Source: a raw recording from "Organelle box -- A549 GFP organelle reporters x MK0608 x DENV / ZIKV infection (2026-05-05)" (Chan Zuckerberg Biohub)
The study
Live A549 human lung adenocarcinoma cells carrying one GFP organelle marker and one mCherry virus reporter are imaged in 3D by spinning-disk confocal. Wells combine MK-0608, an inhibitor of viral genome replication, or its solvent DMSO with no infection, DENV or ZIKV.

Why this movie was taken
It is one of 16 fields of the uninfected, drug-treated well (MK-0608, 30 µM); uninfected DMSO fields (well D2) are the vehicle comparison. Top left: GFP-G3BP1, a stress granule marker, as a maximum projection that may miss part of the cell depth. Top right: label-free phase, one plane. Bottom left: mCherry pAL40, a DENV infection sensor; from general knowledge, such sensors are anchored in the endoplasmic reticulum and enter the nucleus when viral protease cuts them. Bottom right: merge, GFP green, mCherry magenta. Four frames at 0, 6, 12 and 18 h after the first; 0.353 µm per pixel. Display contrast is fixed, with gamma 0.7, and bright parts can saturate. Bleaching, drift and focus are uncorrected. Cells can move, divide or detach unseen between frames. Fields may overlap and are not independent replicates.

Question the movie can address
How do the distribution and brightness of G3BP1 and the sensor, and the cells' shape and number, compare across 18 h in uninfected cells given MK-0608?

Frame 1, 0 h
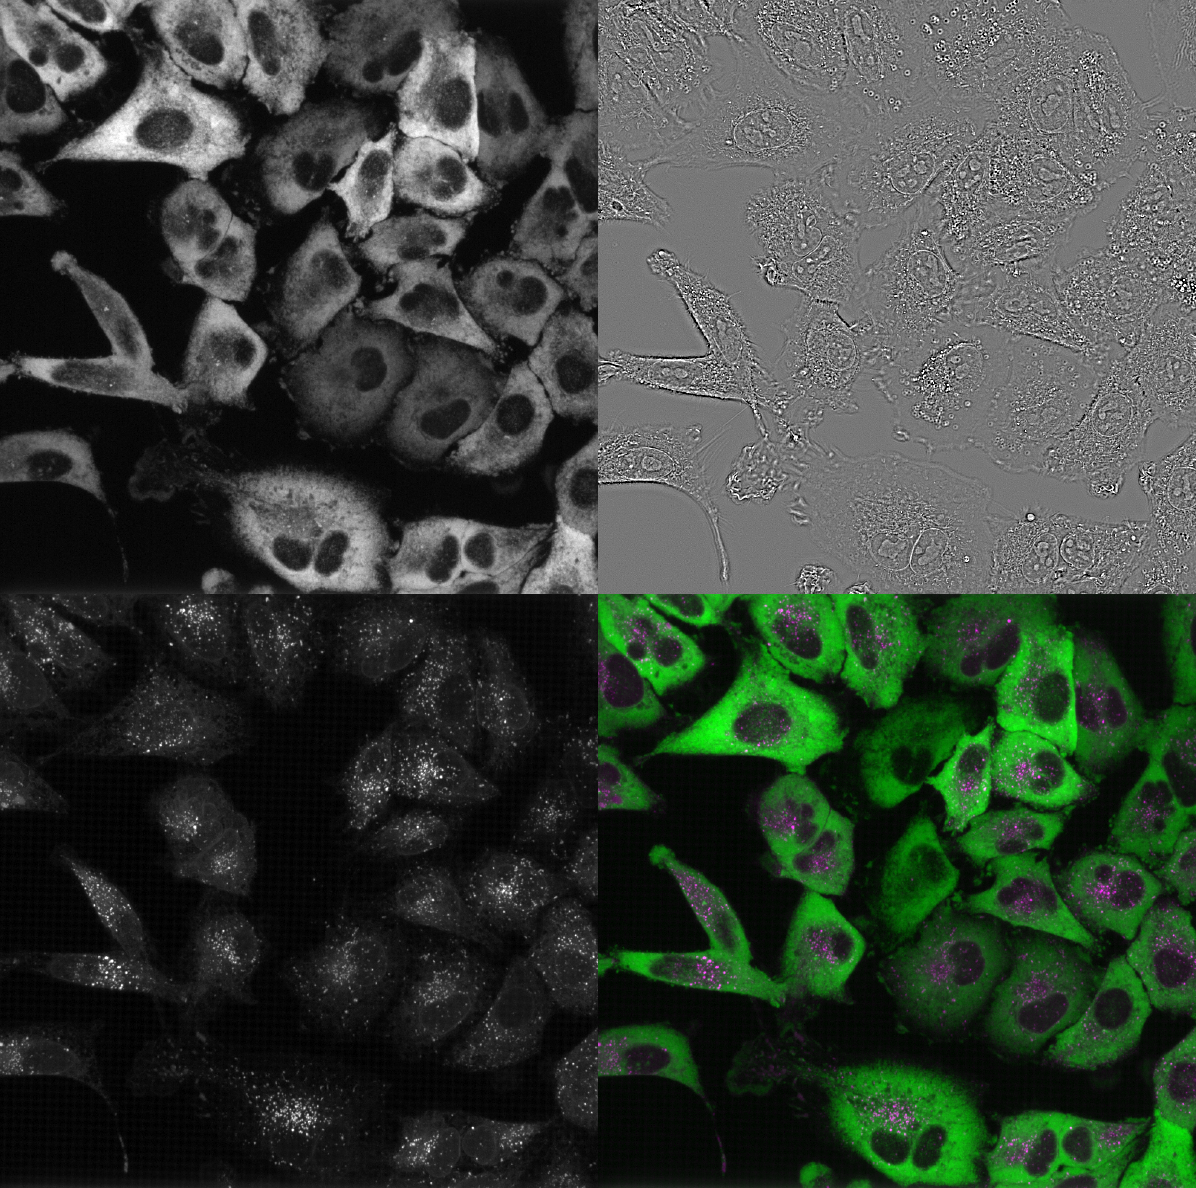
These A549 lung carcinoma cells carry two reporters of viral stress, and with no virus present both appear to be at rest. G3BP1 is an RNA-binding protein that normally stays dispersed in the cytosol; when translation initiation stalls, mRNA released from polysomes drives it to condense into stress granules (PMC10824102). Here it fills the cytoplasm and is largely excluded from nuclei, with only isolated tiny specks, about one per cell. Its level differs severalfold between neighbours, probably reflecting unequal reporter expression.

The sensor should stay anchored in the ER until dengue protease cuts it; a related ER-anchored reporter gained no nuclear signal in uninfected cells (PMC9640912). Its faint haze is about as bright over nuclei as beside them, and a few nuclei with thin cytoplasm look slightly brighter, with a fine rim. This fits sensor in the nuclear envelope, and no nucleus fills brightly as cleavage would predict. Much of the signal is in puncta clustered beside nuclei, perhaps because acid-resistant mCherry accumulates in lysosomes. Two neighbouring G3BP1-positive cells show almost no sensor, so they could not report cleavage.

MK-0608 is a nucleoside analogue aimed at the viral polymerase, so without infection this well tests whether the drug itself disturbs the host. The cells are spread and attached in a patchy monolayer, some spindle-shaped with trailing tails. One large cell is binucleate and extends a thin lamella into the gap, and several others have a small G3BP1-free sphere beside the nucleus. One frame cannot separate drug effects from ordinary A549 variability.

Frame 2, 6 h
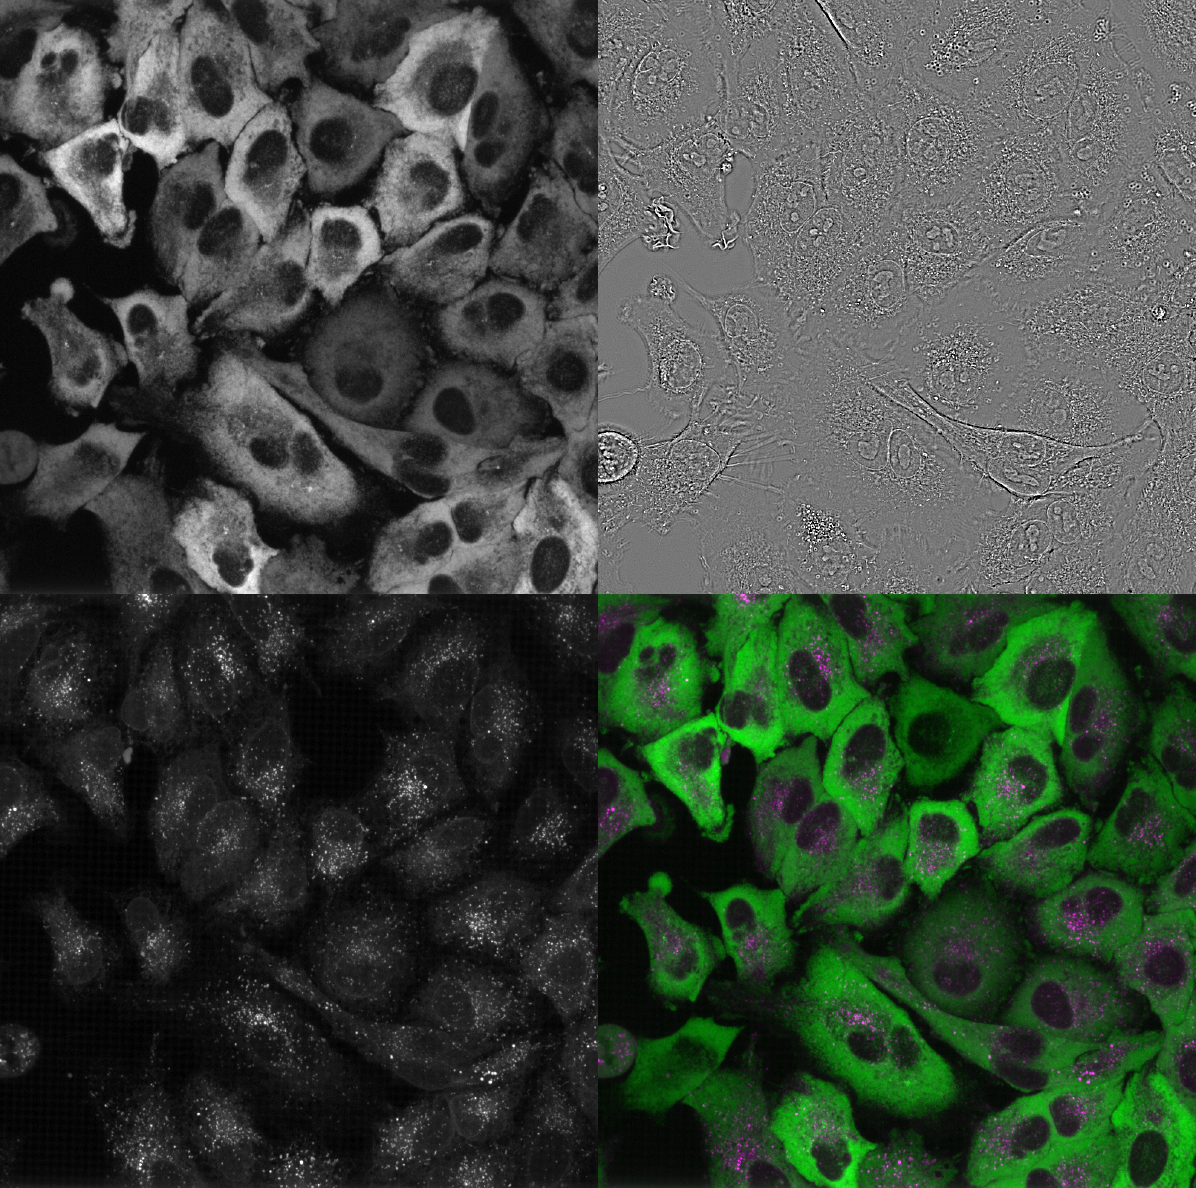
The monolayer is actively rearranging and closing its gaps, so six hours in MK-0608 have not stopped these cells from moving, spreading or entering mitosis. The large binucleate cell has elongated and its nuclei have moved about 35 µm, on the side where it had extended a thin lamella, while nearby cells shifted far less; this is real migration. Cells now occupy much of the bare area it left, including a long spindle-shaped cell stretched along its flank. Thin straight fibres beside another cell look like retraction fibres left by movement. More cells are in view, but immigration and division cannot be told apart for most.

One rounded cell at the field's edge is very probably in metaphase. G3BP1 fills it with no nuclear outline, except for a thin dark bar across the middle that matches a chromosome plate, and the sensor puncta leave this central zone. Next to it a spread cell has almost no sensor, a second such site besides the sensor-poor cell in the upper monolayer.

Elsewhere G3BP1 still fills the cytoplasm, with only sparse specks, so there is no sign of a widespread stress granule response. The sensor haze over nuclei has not risen relative to that beside them, so there is no sign of cleavage, and nuclear rims again support envelope anchoring. The brightest perinuclear puncta are slightly dimmer; bleaching or focus could explain that.

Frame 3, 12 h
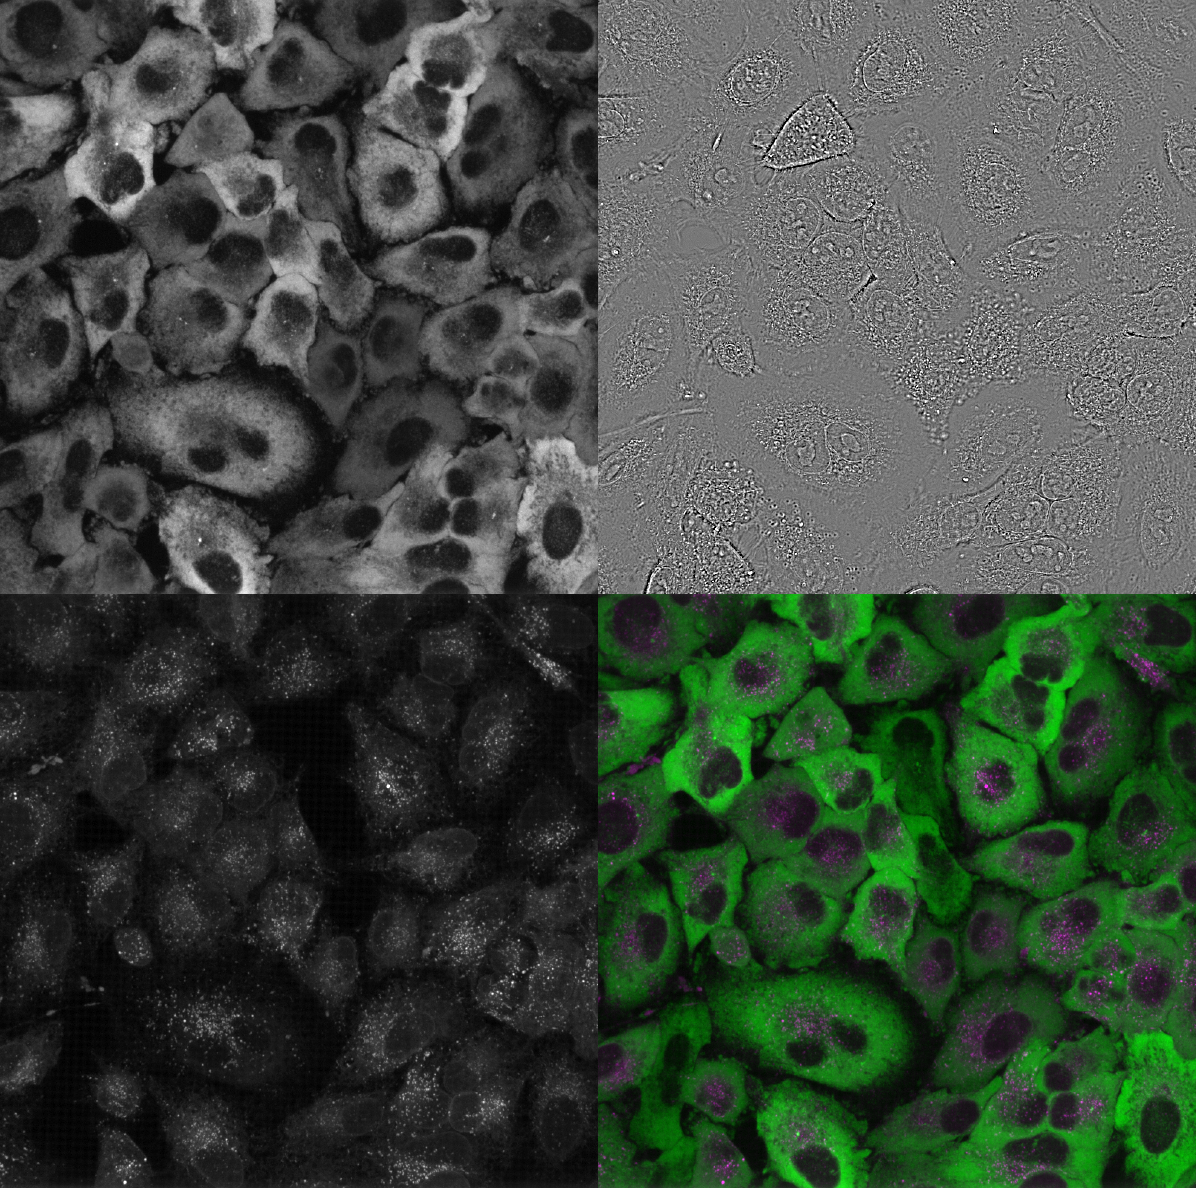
The monolayer keeps filling in under MK-0608: the large gap on one side has shrunk to a small hole, and more, often smaller cells are packed together. Division probably contributes. Two small cells with small, irregular nuclei now lie side by side at one margin, possibly recent daughters, though no cleavage was caught. The metaphase-like cell at the edge is no longer identifiable, so the outcome of its division is unknown. Two elongated, sensor-poor cells lie where one stood at 6 h. They could be its daughters, but two sensor-poor cells already occupied this neighbourhood at 0 h, so regrouping by migration is as plausible. A separate sensor-poor cell persists near the edge. The large binucleate cell has broadened into an oval, turned, and moved roughly another 20 µm, and still has both nuclei. One compact, strongly contrasting cell has little G3BP1 nuclear exclusion, perhaps because it is thicker or partly overlying its neighbours.

G3BP1 remains diffuse and cytoplasmic, with isolated specks that do not spread through the population, arguing against sustained stress granule assembly. The sensor haze over nuclei stays about level with the haze beside them, so no nuclear release is apparent. Its brightest puncta dim again although the faint ER haze does not. This selective loss fits turnover or dilution of old sensor in the puncta better than uniform bleaching, but newly made sensor could mask bleaching, and focus affects puncta most.

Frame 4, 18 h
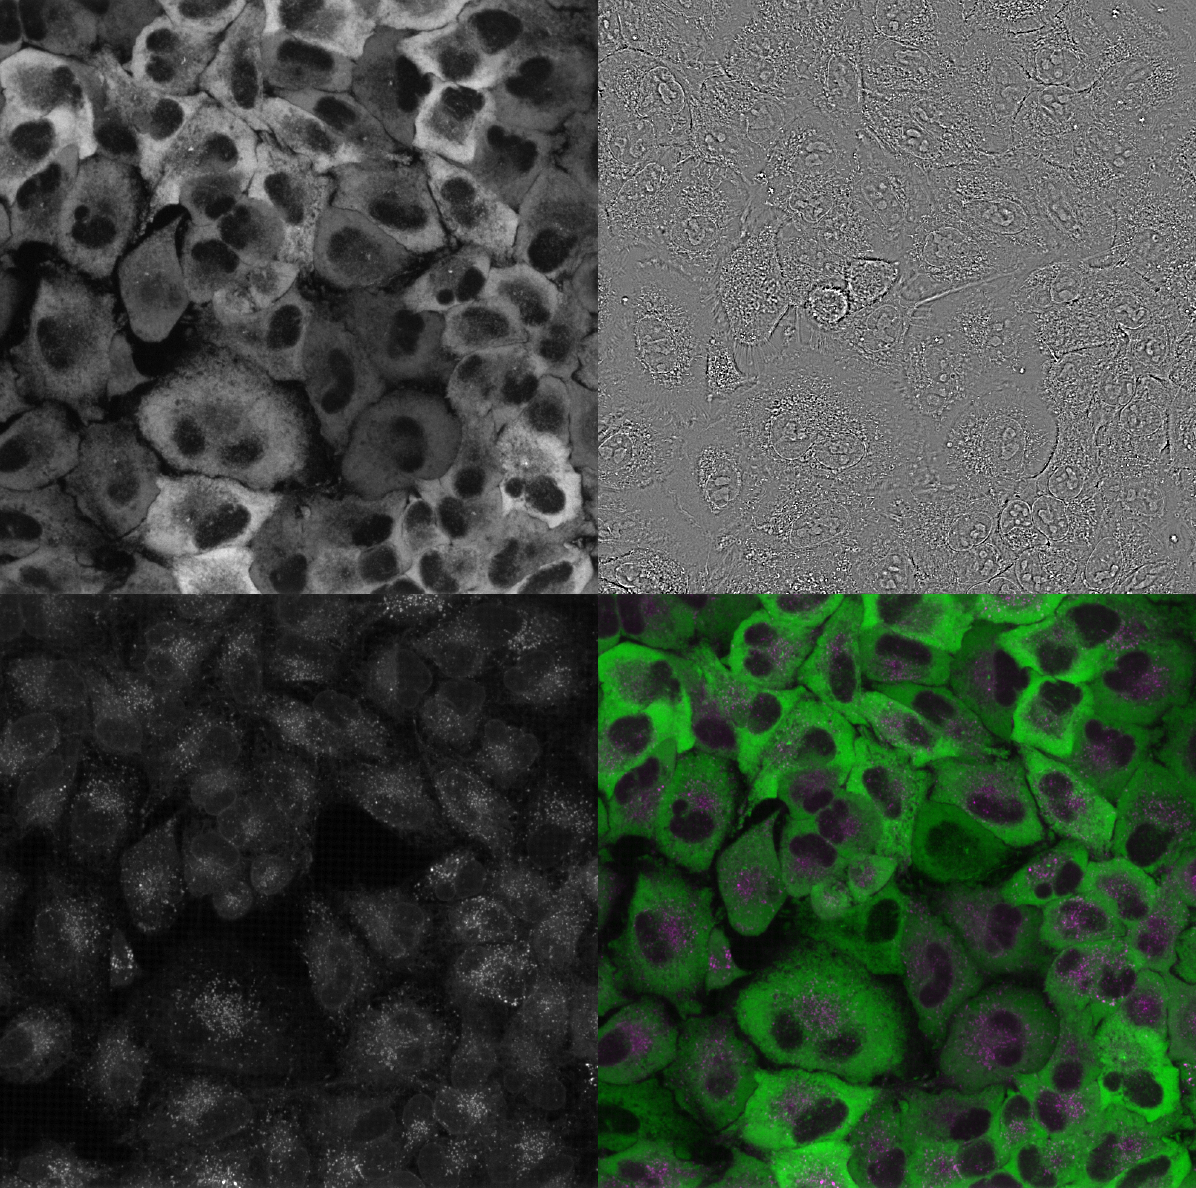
The cells have kept crowding together and trading neighbours through 18 h in MK-0608, so the uninfected monolayer stays motile and its population has nearly doubled, from about 38 to roughly 70 cells in view. The two sensor-poor cells have apparently separated: one is now broad and rounded, the other spread just above the binucleate cell. Gaps have not simply closed, since bare patches now flank a teardrop-shaped cell. Two small, high-contrast cells sit together in a central cluster, possibly recent daughters, though rounding from poor attachment could look alike.

The binucleate cell is rounder, has moved only about 5 µm since 12 h as neighbours crowd it, and keeps both nuclei, its sensor puncta gathered beside them, probably around the centrosome. Several cells have a small G3BP1-free sphere beside the nucleus. Some of these spheres carry a fine sensor rim like that of the main nucleus, so they are probably micronuclei or nuclear lobes rather than vacuoles. Similar spheres were present at 0 h, so they did not first arise during filming.

G3BP1 remains diffuse, and the sensor haze over nuclei is still about level with that beside them, giving no sign of a sustained stress granule response or sensor cleavage. The brightest puncta have about half their starting intensity while the haze has not fallen, which favours turnover or dilution but does not exclude bleaching or focus. Only the DMSO fields can show whether the drug subtly alters growth or nuclear shape.

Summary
These uninfected A549 cells carry two reporters that should respond to stress or infection, and neither clearly did over 18 h in MK-0608. G3BP1 is known to condense with untranslated mRNA when translation initiation stalls (PMC10824102); here it stayed dispersed in the cytoplasm, with only isolated specks. The sensor is expected to remain in ER membranes until viral protease releases it, as a related reporter does (PMC9640912). Its faint haze and nuclear rims fit that, while perinuclear puncta, probably lysosomal, carried much of its signal.

The population itself was active. At 0 h the cells formed a patchy monolayer with spindle-shaped members. By 6 h they had spread into gaps, and one rounded cell showed a probable metaphase plate. By 12 h the large gap had shrunk to a small hole. At 18 h they were still exchanging neighbours, with many smaller cells and some bare patches. Division and immigration probably both contributed. A large binucleate cell migrated about 35 µm in the first 6 h, then slowed to about 5 µm in the last, keeping both nuclei in every frame.

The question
Largely answered for this field. G3BP1 is diffuse and cytoplasmic in all four frames and varies widely between cells; its typical brightness falls only slightly. Specks stay near 40 per frame while cell number nearly doubles, and uninfected DMSO fields show a similar density. The sensor haze over nuclei stays about level with the haze beside them (ratio 0.9 to 1.0), as in DMSO, so there is no rise suggesting cleavage, though strict nuclear exclusion cannot be claimed. Its brightest puncta lose about half their intensity while the haze does not fall. Puncta also dim in three DMSO fields, by roughly 30 to 40%, so the drug is not needed for this; turnover, dilution, bleaching and focus remain possible. Cell number rises from about 38 to roughly 70, and cells cover about 90% of the field instead of 63%; coverage also rises in DMSO. Brief granule responses could fall between frames. A few overlapping fields from one well per condition cannot exclude a subtle drug effect, and a positive control would confirm that the reporters can respond.

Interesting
The large binucleate cell keeps two nuclei for 18 h without visibly dividing. It may be a stable polyploid cell, from failed cytokinesis or fusion; persistence is fairly certain, arrest is not. Multinucleate cells also occur in DMSO. DNA staining, a cell-cycle reporter and longer tracking would test this.

Small G3BP1-free spheres lie beside some nuclei from 0 h onward, and some carry a sensor rim like the nuclear envelope. They are therefore probably micronuclei or nuclear lobes rather than vacuoles. Similar small bodies appear in DMSO, so nothing here ties them to the drug. DNA and lamin staining, with blind counts against DMSO, would test both points.

A few G3BP1-positive cells nearly lack the sensor: two neighbours at 0 h, one in that site at 6 h and two at 12 h, with another near the edge from 6 h. This could be silencing or loss of the reporter, inherited or not, since kinship is uncertain. The low signal is clear; its cause is not. Frequent imaging for lineage, then sorting these cells and measuring reporter DNA and RNA, would separate silencing from loss.

